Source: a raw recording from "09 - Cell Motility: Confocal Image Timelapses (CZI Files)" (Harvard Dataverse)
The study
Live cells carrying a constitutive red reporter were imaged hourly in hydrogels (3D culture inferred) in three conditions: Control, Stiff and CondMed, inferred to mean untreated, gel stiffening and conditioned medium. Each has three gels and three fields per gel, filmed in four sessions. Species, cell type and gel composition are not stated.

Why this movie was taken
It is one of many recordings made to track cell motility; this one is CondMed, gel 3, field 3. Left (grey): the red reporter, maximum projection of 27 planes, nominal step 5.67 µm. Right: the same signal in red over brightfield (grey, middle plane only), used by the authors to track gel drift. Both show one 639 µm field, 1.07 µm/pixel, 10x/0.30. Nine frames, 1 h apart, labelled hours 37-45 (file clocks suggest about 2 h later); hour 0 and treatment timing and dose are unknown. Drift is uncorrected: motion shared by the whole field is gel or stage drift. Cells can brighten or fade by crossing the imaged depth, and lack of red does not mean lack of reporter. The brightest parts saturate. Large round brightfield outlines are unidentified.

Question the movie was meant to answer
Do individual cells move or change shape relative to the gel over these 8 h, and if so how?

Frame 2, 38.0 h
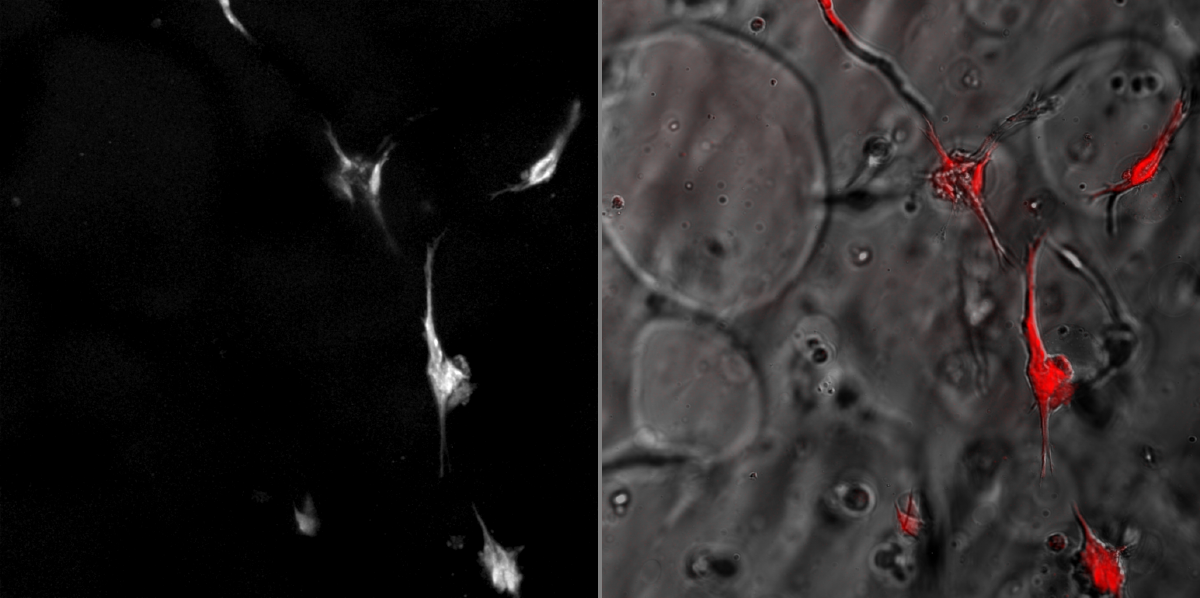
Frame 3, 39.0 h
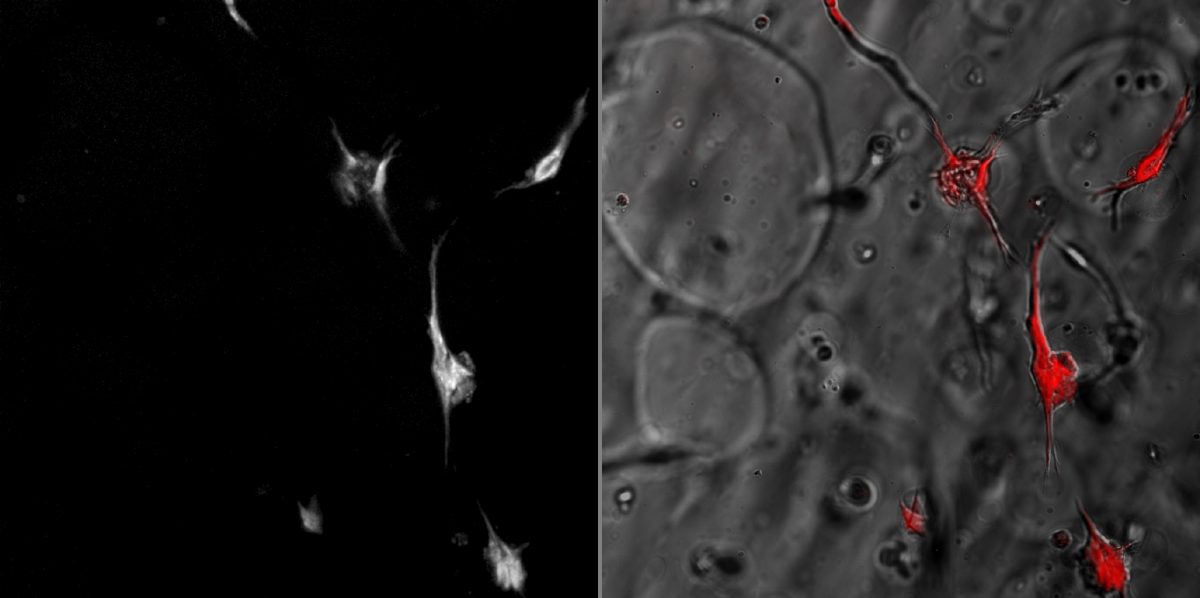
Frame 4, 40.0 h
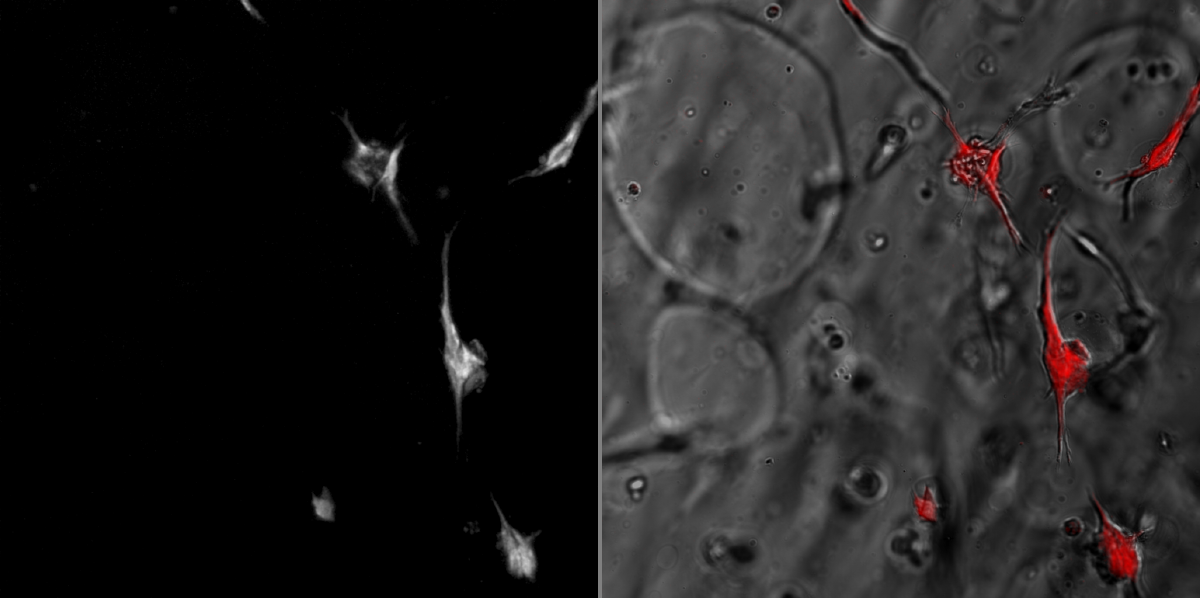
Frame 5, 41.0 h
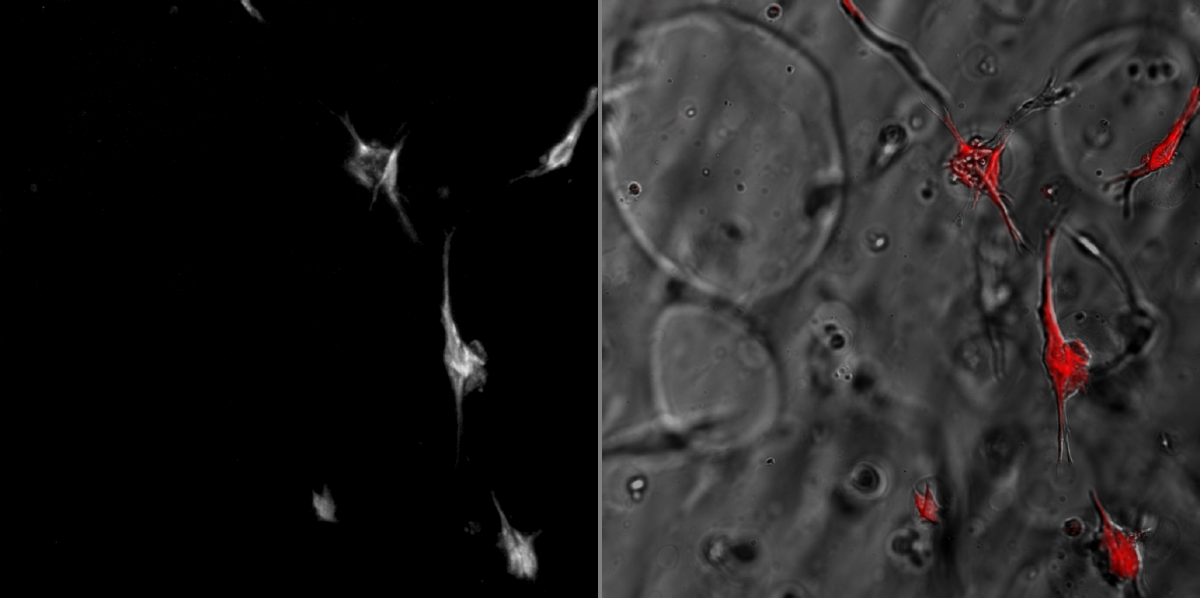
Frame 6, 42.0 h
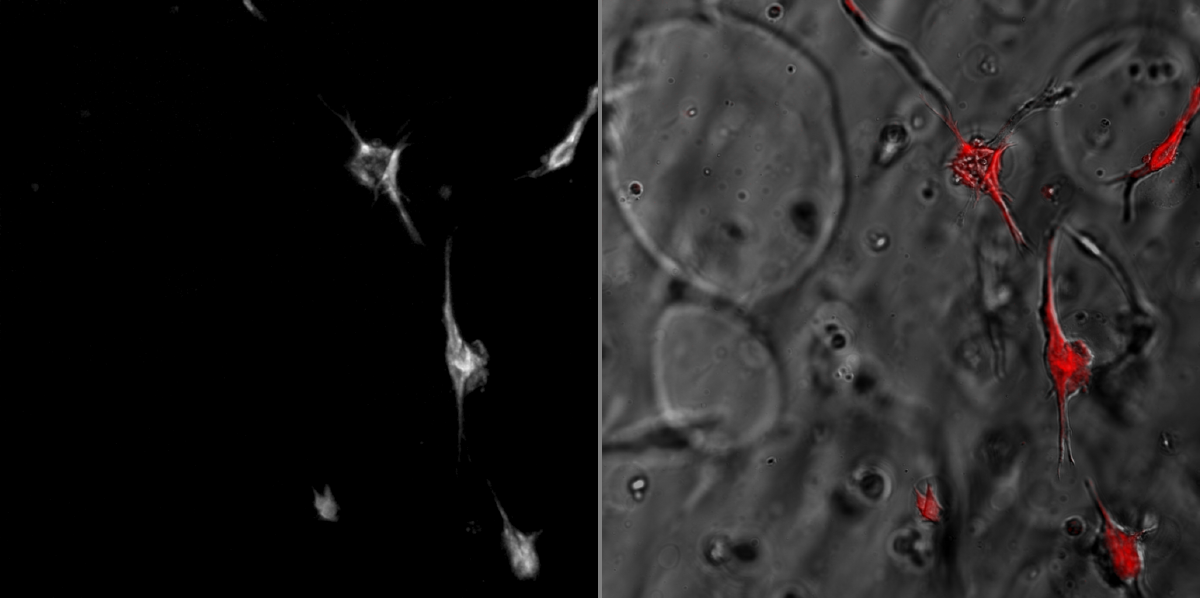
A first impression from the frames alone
A cell crosses the rim of a round structure front first, stops, then turns back. Seen: a process crosses the rim, the trailing process goes, the body follows (about 35-40 µm between 39 and 40 h) and the tail releases at 42 h. The cell pauses at 43 h and moves back about 18 µm at 44 h, while nearby particles stay put. Known: front-body-rear order is typical of mesenchymal migration in degradable gels. Inference: it may be entering a cavity or soft inclusion, or crawling over a surface. The reversal after full rear release suggests it re-polarised, for example because it lost support inside or was drawn back to the rim. This is the only clear translocation in the field.

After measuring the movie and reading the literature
Cell crosses round outline, then slides alongside it
In an hourly movie of cells in a gel, one out-of-focus cell (1 of 1 followed) passed across the edge of a large round structure as seen from above and let go of its tail, but its reported turn back was mainly a sideways move that brought its body no nearer the edge in that hour.

What cannot be tested comes first. This is 1 cell in one event, seen hourly in one brightfield plane, and nothing like it was found in 5 other movies, which were only partly inspected close up. Entry into the round structure needs a z-stack that is not available, and projection alone could make a cell passing over or under an edge look like one crossing it.

What is seen is an ordered movement. A process reaches across the rim by frames 2-3, the opposite process shortens, and in the next hour the dark body core moves 47-54 µm to the other side at four thresholds. Counting neck and rim as part of the object gives about 31-37 µm, so the first reader's 35-40 µm stands as a whole-object value. A neck stays in frames 4-5 and is gone in frame 6. A static dark object inside the outline gives sham steps of 0.3-1.1 µm; a particle outside gives up to 5.1 µm in frames 1-3, so I claim no movement from steps of that size. Drift and focus do not explain the main step. Front-body-rear order is ordinary for a crawling mesenchymal cell (established knowledge; rear retraction in 3D).

The turn back is not confirmed. The frame 7-8 step is 15-18 µm, mainly parallel to the rim. Centroid distance to the rim is 37.5, 38.6, 39.8 and 36.7 µm in frames 6-9, and the near edge also recedes from frame 7 to 8. Against me, both come 3-5 µm closer in frame 9, where a bulge points toward the entry site. A return may be starting, but the movie ends.

The cause is untested. The body step falls in the same hour as a gel-wide jump of about 17 µm, with about 20 µm in the other field of that gel, where a stretched dark mass also rounds and leaves. Mechanical triggering is therefore a serious rival, although the front had crossed before. The cell's red-background shadow is displaced more than the rim's (about 27-32 against 10-15 px), which hints at a different depth and so at passing over or under; this is uncalibrated and partly failed. It also shows why missing red is not missing reporter.

The record reports no results, and I found no paper for it. The nearest known result, cells that stop, round and reverse at microlane ends, is better documented than this. Only the setting is left as new. I read it as an ordinary migration step past a round gel structure followed by sideways movement, and score it low.

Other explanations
1. Mechanically triggered release or elastic recoil (22%). For: body step and shared 17-20 µm jump fall in one interval in 2 of 2 CondMed Gel3 fields; in the second, a stretched dark mass rounds at frame 4 and has left its place by frame 5. Against: the front had crossed before the jump; neighbouring objects keep their relative places; the cell moves left while the image shifts right; the tail releases by frame 6, up to two hours later.
2. Passive floating or drifting object (8%). For: opaque, defocused, rounds up; the sideways move after release could be passive. Against: ordered processes and a persistent neck in frames 1-5.
3. Focus, shadow or projection artefact (5% for the displacement). For: strong defocus, single plane. Against: 47-54 µm core step against 0.3-1.1 µm for a static dark object inside the outline, texture sharpness there little changed. Projection is a different matter for 'entry': it could fully produce the appearance of crossing a wall.
4. Re-polarisation and return, as first read (15%, judged separately for frames 7-9). For: the move is toward the height of the entry site; 3-5 µm approach and bulge in frame 9. Against: body distance to the rim slightly rises from frame 7 to 8 at all four thresholds.

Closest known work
Nearest: PMC7153896 (opened passages): MDA-MB-231 cells on microlanes stop at an end, become short and almost round, and repolarise, reversal time about 100 min. Same: directed move, rounding, hour-scale stop at a boundary. Differs: 2D patterns, many cells, true reversals; our cell shows no established reversal. What is left as new: only the setting, one cell passing the projected edge of a round structure in a gel.
PMC3112217 (opened passages): cells at tapered channels permeate or turn around. Differs: microchannels, known geometry, counted outcomes.
PMC6863396 (opened passages): rear retraction in 3D matrix by caveolae and RhoA. Same: elongated cell with rear retraction. Differs: mechanism measured, fibrillar matrix.
PMC12116776 (opened passages): phase-separated porous gels for cells; pores 2-40 µm; no matching event in the passages read.
PMC9980292 (opened passages): conditioned medium activates lung fibroblasts in a synthetic hydrogel; link to this dataset unverified.

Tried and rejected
Red-shadow template matching for depth: weak for the cell (r 0.52-0.61; best fits at the search limit in frames 8 and 1; implausible in frame 2), so frame 8-9 centroids and profiles serve only as a hint. Comparing cell depth early and late failed because frame 1-2 shadows merge with neighbours. My first statement that the reader's 35-40 µm was too small was withdrawn: the value depends on whether neck and rim are included. Difference maps contain padding artefacts; edge hits were not counted unless seen in raw crops. Contact or signalling with the neighbour's retracting tail was dropped: they overlap in projection only.

